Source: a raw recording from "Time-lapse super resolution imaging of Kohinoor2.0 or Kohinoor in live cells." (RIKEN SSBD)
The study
The authors image live COS7 cells (African green monkey kidney line) expressing the photoswitchable green fluorescent protein Kohinoor or its engineered variant Kohinoor2.0, using SPoD-OnSPAN, which reconstructs super-resolved images from polarization-modulated exposures at about 1 W/cm2 (488 nm excitation and on-switching, 405 nm off-switching).

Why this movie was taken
It is one of eight short actin series comparing the two proteins, four cells each, chosen for similar expression of co-expressed mCherry (not shown). This cell expresses mCherry-P2A-LifeAct-Kohinoor2.0; greyscale is reconstructed LifeAct-Kohinoor2.0 on actin filaments. No drug or stimulus is recorded. Each image was computed from 18 exposures taken in 6 s. The cell was imaged every 3 min, but only selected time points are kept: 5 frames, inferred to be at 0, 1, 2, 3 and 4 h; no clock is printed. Single filaments cannot be reliably followed across these gaps. The field is 10.2 µm wide (0.02 µm per pixel), part of a cell. Contrast is fixed (gamma 0.55) and shared by all eight cells, without bleach or drift correction, so brightness may reflect bleaching or focus as well as actin.

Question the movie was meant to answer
How do the reconstructed actin signal and structure compare between time points over repeated imaging with this protein?

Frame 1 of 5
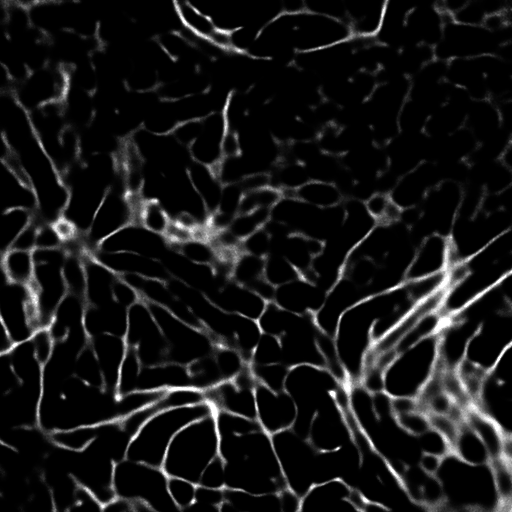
This COS7 cell's actin cortex and bundles are built from filaments that normally turn over: subunits add at barbed ends, cofilin helps sever and disassemble older filaments, crosslinkers such as α-actinin bundle them, and myosin II pulls on the bundles. In other work actin in stress fibres exchanges with a time constant near 5 min (PMC9639824). LifeAct binds filaments only with micromolar affinity and its site overlaps those of cofilin and myosin (PMC7717565), so LifeAct-Kohinoor2.0 reports where filamentous actin is concentrated but could slow turnover if abundant. Each protein must also survive repeated on- and off-switching for the signal to last. The experiment asks how much signal and structure remain over hours of such imaging.

At the start the cell holds a well-developed, mixed network. Closely packed, nearly straight bundles converge on a bright junction at one side, an arrangement that suggests crosslinked fibres under tension, though myosin and force are not measured. Right beside them lies a dense, hole-filled actin meshwork, and a second holey patch forms a short band near the centre. Elsewhere, thinner strands branch and meet at nodes, enclosing polygonal, actin-poor meshes; in the close-up several fan out from a node beside an actin ring about 0.45 µm across, whose identity is uncertain. Another region carries only faint, short segments, perhaps sparse cortical actin, although out-of-focus or dim filaments could be broken up by the reconstruction. Each strand may contain many filaments. This is the baseline; one frame cannot show turnover.

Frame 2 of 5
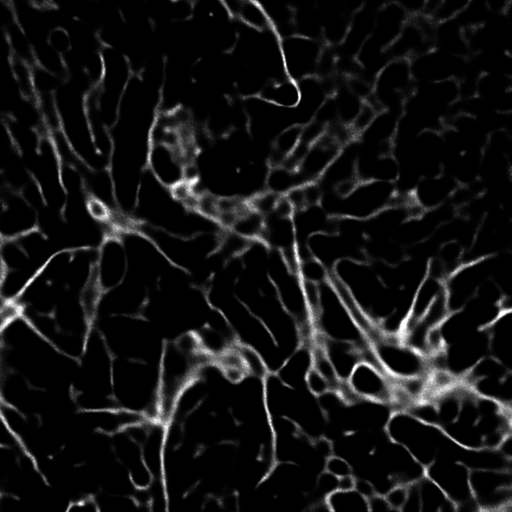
Over roughly an hour the cell has rebuilt most of this network while keeping its general character, as expected if filaments are exchanged many times while crosslinkers and myosin keep gathering new ones into bundles. The close-set straight bundles and their bright junction are no longer there, and the arched bundles and much of the polygonal mesh below the ringed node have gone as well. The hole-filled meshwork that bordered the straight bundles now dominates their region, with a few straight bundles radiating from it at new angles, including a long one reaching toward the centre; a hooked bundle has also come into view beyond the central band. Disassembly with regrowth and sliding of bundles by myosin could all contribute, and the long gap cannot separate them.

The node with its small ring and the holey central band both reappear about 0.9 µm away in nearly the same direction. Such a shared move suggests drift of the cell or stage, or bulk flow, rather than new sites, so both are probably longer-lived arrangements whose filaments were replaced. The formerly sparse region now holds more continuous strands, from new assembly or a focus change.

LifeAct-Kohinoor2.0 signal falls by about a quarter across the field, and by over a third where the arched bundles were lost. Actin loss, defocus or early loss of switchable protein could each contribute, but fine strands are still clearly outlined.

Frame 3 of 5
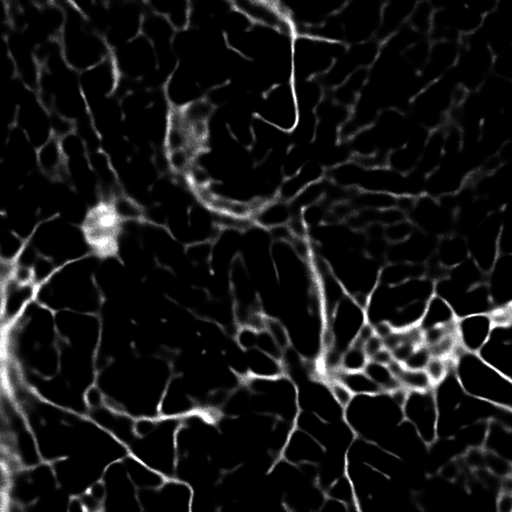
Over this interval, again about an hour, the cell reshapes its actin locally while some larger arrangements seem to last. The meshwork with radiating bundles has become a compact lattice around many openings, mostly a few tenths of a micrometre wide, and a straight bundle ends at a dense spot on its edge. Crosslinking or myosin pulling could gather bundles this way, as could new branched assembly, although reconstruction may sharpen the walls.

The hooked bundle, the central arc and the long straight bundle all have likely counterparts within about 0.5 µm. Their filaments have probably been replaced, so crosslinkers or anchorage may preserve the architecture; the partly shared shift suggests some drift. The ringed node is now a dense patch about 1 µm across, which favours a lasting hub without proving it. A thick bundle has appeared or moved in at the opposite side, while the arched bundles nearby are gone.

LifeAct-Kohinoor2.0 shows no general dimming, so usable signal and organised actin persist.

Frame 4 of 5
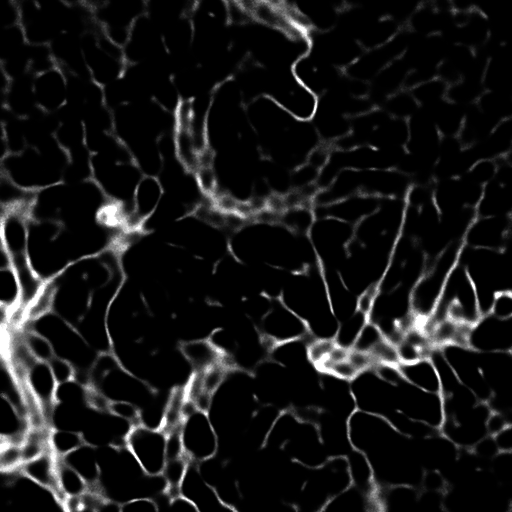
Over about an hour the cell again rebuilds its actin region by region, most strongly beside the thick bundle that runs along the limit of the field, where LifeAct-Kohinoor2.0 signal about doubles. There the long oblique bundle is no longer recognisable, and a denser network of branching strands and short parallel bundles encloses rounded openings, mostly about 0.3 µm wide with a few of 0.6 to 0.7 µm or more where they merge. New assembly, splaying of existing bundles or inflow of neighbouring actin could each produce this.

The dense hub and its curved link to the thick bundle have counterparts close to their earlier sites, strengthening the case for a lasting anchorage, although its filaments have probably turned over; the hub's brightest part is now smaller and has a short tail. The hooked bundle's formerly straight limb is now S-shaped, suggesting slackening or compression, if it is the same bundle. The lattice has become a flatter band with new straight bundles radiating from it, while the old straight bundle's likely successor is thinner.

Fine strands in the sparse upper region look fainter and more broken, from actin loss or defocus. Outside the growing network the signal falls by about an eighth, while total signal rises, so the change is regional and argues against severe overall loss of working LifeAct-Kohinoor2.0.

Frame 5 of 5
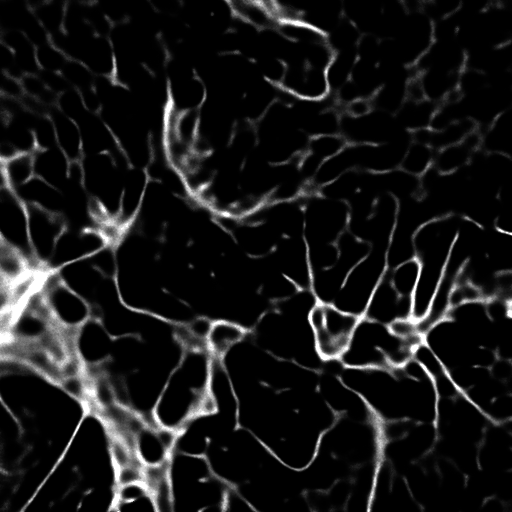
Over this last hour or so the cell replaces the thick bundle and branching network at the side of the field with a broad, more continuous actin band that has fewer openings. The lower part of the old bundle no longer occupies its former site; a sparse gap opens there, and the new band lies obliquely across the region. Concave margins of the band meet at a bright vertex from which a straight bundle extends into the gap, a shape that suggests pulling against an anchor, probably by myosin II, though force is not measured. Inward movement of the bundle, merging with its neighbours or new assembly could each produce the band.

The hub's rounded body gives way to a spiky star, yet its link to the neighbouring actin persists and is straighter, so the anchorage seems to outlast its internal structure. In HeLa cells, actin rings turn into stars mainly through Arp2/3 activity without needing myosin (PMC5316839), so tension need not be the cause. The lattice coarsens to fewer, larger openings, with several radiating bundles still matched. The hooked bundle largely loses its S-bend, and the central band tightens into a smoother arc.

Fine strands in the upper region are more continuous again, so their earlier fading was reversible, favouring defocus or actin turnover over bleaching. After about 80 imaging rounds, LifeAct-Kohinoor2.0 still resolves fine, organised actin. Total signal is about a sixth above the start, but this rise comes from the new band; the rest of the field is about a quarter below its starting level.

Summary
This COS7 cell maintains an organised actin network while continually changing its layout. In other work, actin in stress fibres exchanges within minutes (PMC9639824), while crosslinkers, myosin and anchorage can preserve larger structures. LifeAct-Kohinoor2.0 shows where filaments concentrate, but not their turnover or tension. At 0 h (times inferred), close-set bundles converge on a bright junction, with a hole-filled meshwork beside them and a looser polygonal mesh elsewhere. By about 1 h the bundles are gone and the meshwork, with radiating bundles, occupies their region; by 2 h it is a compact lattice, which is flatter at 3 h and has fewer, larger openings at 4 h. At the opposite side of the field, a thick bundle is evident at 2 h and a branching network beside it at 3 h; by 4 h a broad oblique band with concave margins replaces them, leaving a sparse gap where the bundle's lower part had been. A hub and central arc have likely counterparts in every frame, and a hooked bundle from 1 h onward. In the first hour hub and arc shift together by about 0.9 µm, so drift or bulk flow contributes; later shifts are mostly 0.2 to 0.3 µm. The cell therefore probably rebuilds actin locally around some longer-lived arrangements, with focus changes also possible.

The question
This movie answers the question partly. Bright bundles and fine strands remain resolved in all five frames. Relative to frame 1, total displayed signal (gamma removed) is 0.74, 0.95, 1.11 and 1.17 in frames 2 to 5. The rise comes from the new band: outside that region, signal falls by about a quarter in the first hour and ends about a quarter below the start, with a partial recovery at 2 h. The upper half ends near its starting level, so the loss is regional and unlike steady, uniform bleaching, though modest bleaching could be hidden. Structure changes substantially in every interval, so signal persists without the network being static. Fine strands in the upper region fade in frame 4 and are more continuous in frame 5, favouring defocus or actin turnover over irreversible bleaching there. Other cells vary: three further Kohinoor2.0 cells end at 0.64, 0.68 and 1.32 of their start, and two Kohinoor cells at 0.45 and 0.78 (the latter on an uncertain time base). The Kohinoor cells start two to four times dimmer on the same scale, but the relative changes overlap, so an advantage in persistence, or absence of phototoxicity, is not shown here.

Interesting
The hub changes from a small ring (frames 1–2) to a dense body (3–4) and a spiky star (5), while its link to neighbouring actin has counterparts in frames 2–5. It may be a lasting actin-organising site, perhaps adhesion- or membrane-associated. Rings of about 0.5 µm become stars through Arp2/3 activity in HeLa cells (PMC5316839), but those change fast, and this ring sits beside a connected node. Confidence is moderate for persistence, low for identity. Continuous imaging with paxillin, cortactin or Arp2/3 markers would test this.

The lattice openings grow from about 0.1 to 0.5 µm in frame 3 to a largest enclosed one near 0.8 µm in frame 5, while their number falls. Wall merging or contraction could coarsen it; confidence is moderate for the change, low for its cause. Faster imaging with myosin II or Arp2/3 inhibition, plus independent super-resolution, would separate mechanism from reconstruction effects.

The hooked bundle is nearly straight along one limb in frame 3, S-shaped in frame 4 and smoother in frame 5. It may buckle under compression and recover; confidence is low because replacement is possible. Continuous tracking and laser severing would test this.

